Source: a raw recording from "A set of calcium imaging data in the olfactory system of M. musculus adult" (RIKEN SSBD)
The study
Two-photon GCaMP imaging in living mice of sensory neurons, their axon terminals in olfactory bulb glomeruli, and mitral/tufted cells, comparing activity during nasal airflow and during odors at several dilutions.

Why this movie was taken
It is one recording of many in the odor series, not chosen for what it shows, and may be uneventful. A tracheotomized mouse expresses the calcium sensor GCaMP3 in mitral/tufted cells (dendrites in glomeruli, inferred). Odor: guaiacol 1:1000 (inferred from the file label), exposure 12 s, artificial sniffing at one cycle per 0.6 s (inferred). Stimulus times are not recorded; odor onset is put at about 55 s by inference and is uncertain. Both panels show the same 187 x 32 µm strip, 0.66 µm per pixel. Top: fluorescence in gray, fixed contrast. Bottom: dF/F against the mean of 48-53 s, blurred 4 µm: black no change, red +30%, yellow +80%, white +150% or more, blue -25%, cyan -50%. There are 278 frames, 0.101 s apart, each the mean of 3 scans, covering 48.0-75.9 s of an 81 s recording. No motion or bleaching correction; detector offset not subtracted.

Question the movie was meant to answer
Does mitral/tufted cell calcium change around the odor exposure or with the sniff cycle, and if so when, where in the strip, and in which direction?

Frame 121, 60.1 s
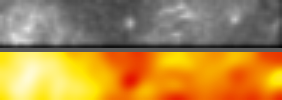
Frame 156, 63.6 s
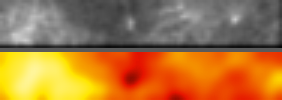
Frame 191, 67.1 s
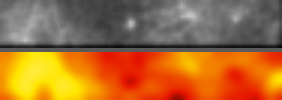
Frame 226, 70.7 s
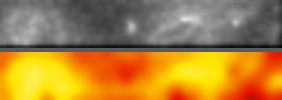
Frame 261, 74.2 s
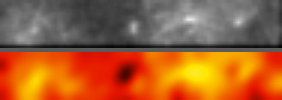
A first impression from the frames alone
Near-end tufts rebound at the inferred odor end, above their late odor plateau. Near-end calcium is sagging at 67.0-67.1 s, then is clearly stronger at 67.8 s and clips at 68.6 s. The notes give about 90% before, one skipped trough at 67.5-67.7 s, and then about 120%. The first zone is near a trough at 67.8 s, so the jump is local. It precedes the along-strip drift the notes date to about 68.5 s. In the repeat trials cited in the notes it falls 12.1-12.2 s after each response onset, although onsets vary by up to 0.8 s, which fits the 12 s exposure. A calcium rise when the stimulus ends is unusual for purely odor-driven excitation. Possible causes (inference) are sensory neurons leaving depolarization block or saturation as concentration falls, loss of presynaptic or lateral inhibition, or a valve pressure artifact. Depolarization block is attractive because this zone is also the more steady, weakly modulated one.

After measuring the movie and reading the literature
Calcium in one glomerulus rebounds as odor ends
About 12 seconds after the smell response began, when the odor was probably switched off, the fading calcium signal in one glomerulus-like patch of a mouse olfactory bulb jumped back to about its earlier level for one to two seconds before decaying, in all four repeats examined.

What cannot be tested comes first. There is no stimulus trace, blank valve switch, second exposure length, second dilution or sensory-axon recording for this field. That the event marks odor offset, and why it happens, are inferences.

What is seen is firm but narrow: one glomerulus-like patch in one field, in 4 of 4 trials. Its calcium climbs over about 3 s, holds a plateau, sags, and then rises sharply. In the main movie the color-panel signal goes from 92% to 119%. A sniff trough is skipped: minima of 1.34, 1.36, 1.33 are followed by 1.76 and 1.91. In every trial the largest trough step falls in the same sniff cycle, 12.15-12.75 s after that trial's response onset, although onsets range from 55.14 to 55.94 s. Twelve seconds is the stated exposure.

Could processing have made it? Registration leaves the step unchanged in 4 of 4. Essentially no near-zone pixel saturates, and simulated steady sniffing averaged over three scans gave steps of at most 0.146 against 0.36-0.53 seen. The excerpt covers the whole event. A shift of about 1 pixel does coincide with it in file 26, and the registration control underestimated shifts by 10-35%, so motion may alter the size there. Depth changes cannot be measured directly.

Two parts of the first reading need narrowing. The rebound returns to about the earlier plateau, 0.95-1.08 of its maximum, so it exceeds only the sagged level. It is also not purely local: the dark gap steps in the same cycle, and subtracting it roughly halves or more the near-zone excess while leaving a step in 4 of 4. Zone 1 sniff peaks rise too in 4 of 4, over several cycles; its trend-excess measure was no better than its own earlier cycles and is not relied on.

That zone 1 rises argues against simple release of the near patch from inhibition by zone 1. Relief from a suppression built up during strong odor, with residual odor still present, fits best (about 60%). Lasting sniff modulation in zone 1 agrees with lingering odor. Depolarization block is not favored, since no early onset peak is seen. A valve or airflow effect (25%) remains open.

Offset activity in mouse glomeruli is known. The nearest paper opened, PMC13066794, mentions transitions from ON excitation to OFF activation and proposes release of inhibition; PMC3578271 reports OFF glomerular regions, and PMC6397952 decrement-sensitive output neurons. Left as new is only the form: a sagging, still-excited patch rising within about one sniff. The source paper could not be read and may plot it.

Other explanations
(a) Airflow or pressure step at valve switching: 25%, not excluded. For: locked to a fixed 12 s, and widespread. Against, weakly: odor-free sniffs modulate these zones only 0.02-0.05, but flow could act more strongly on odor-driven neurons. Needs a blank trial.
(b) Release of the near zone from inhibition by zone 1: under 10%. For: near rises as zone 1 declines at onset. Against: zone 1 peaks rise at offset in 4 of 4. Unseen glomeruli could still do it.
(c) A late component timed from onset: about 5-10%. Duration was never varied, so it is not excluded; the abruptness at exactly the stated exposure length argues against.
(d) Lateral motion, clipping, display, averaging: under 3%. Depth shift: under 5%, not directly testable; the bright spot against its surround changed by only -4, +3, +8, +6%.
(e) Spill from out-of-focus tissue as the whole cause: under 5%; it probably contributes, since subtracting the gap cuts the cycle-22 excess from 0.66, 0.49, 0.65, 0.39 to 0.37, 0.27, 0.21, 0.13.

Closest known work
Nearest: PMC13066794 (passages opened): mouse mitral/tufted dendrites in glomeruli, two-photon GCaMP6f, 5 s odors. Same: glomerular calcium changes after odor end; it mentions transitions from ON excitation to OFF activation and rebound excitation after suppression, and proposes release of odor-evoked inhibition. Differs: its main result is an OFF population pattern anticorrelated with the ON pattern; the passages read do not describe a sagging, still-excited glomerulus rising within about one sniff. Only that timing and form is left as new.
PMC3578271 (opened): OFF responses follow stimulus duration; 2% of 91 responding glomerular regions were OFF. Differs: mainly juxtaglomerular cells, bulk dye, pulses typically 2 s, OFF counted apart from ON.
PMC6397952 (opened): spikes of a subset of mouse mitral/tufted cells respond to concentration decrements across sniffs. Differs: spikes, not a glomerular rebound after a long exposure.
PMC5951802 (passages opened): glomerular responses decrease slowly until odor offset, attributed strongly to reduced peripheral input. Same: the sag; no rebound in the passages read.
PMC4585128 (abstract; offset words searched, no match): habituation after 30 s odor.
PMC9352350, PMC7335155, PMC8275716 (passages): no offset rebound in the passages returned.

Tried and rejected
Rejected as the cause: lateral motion (per-frame registration leaves the step unchanged in 4 of 4); saturation (near-zone fraction around the event 0, 0, 0 and 0.000014); repeated frames (none); frame averaging against the sniff rhythm (simulation); an event fixed in recording time; release from zone 1.
Measurements against or weakening the reading: 
- Small shifts coincide with the event in file 26 (about 0.5-0.95 px in x at 12.8-13.4 s; up to 1.05 px by 14.5 s). The registration control returned 0.65-0.70 px for a true 1 px and 1.30-1.35 for 1.5, so shifts are underestimated. A forced 2-3 px shift changed the mean by up to 3.2-4.7%, not trivial against the 7% jumps, though registration does not remove them.
- The trend-excess measure for zone 1 is unreliable: its earlier cycles give up to 0.20-0.27 by the same method, against 0.20-0.26 at cycle 22. The zone 1 rise therefore rests on its peak values, and zone 1 shows no cycle-21 trough jump.
- Zone 1's fixed-window jump was comparable to its baseline jitter in file 27, where that jitter can include the odor onset.
- First-departure times were unreliable for zone 1 and gap in file 27.
- File 29's rebound stays slightly below its earlier plateau maximum (0.95).
- About 2% of zone 1 pixels saturate in the first 3 s, so its onset peak is underestimated.

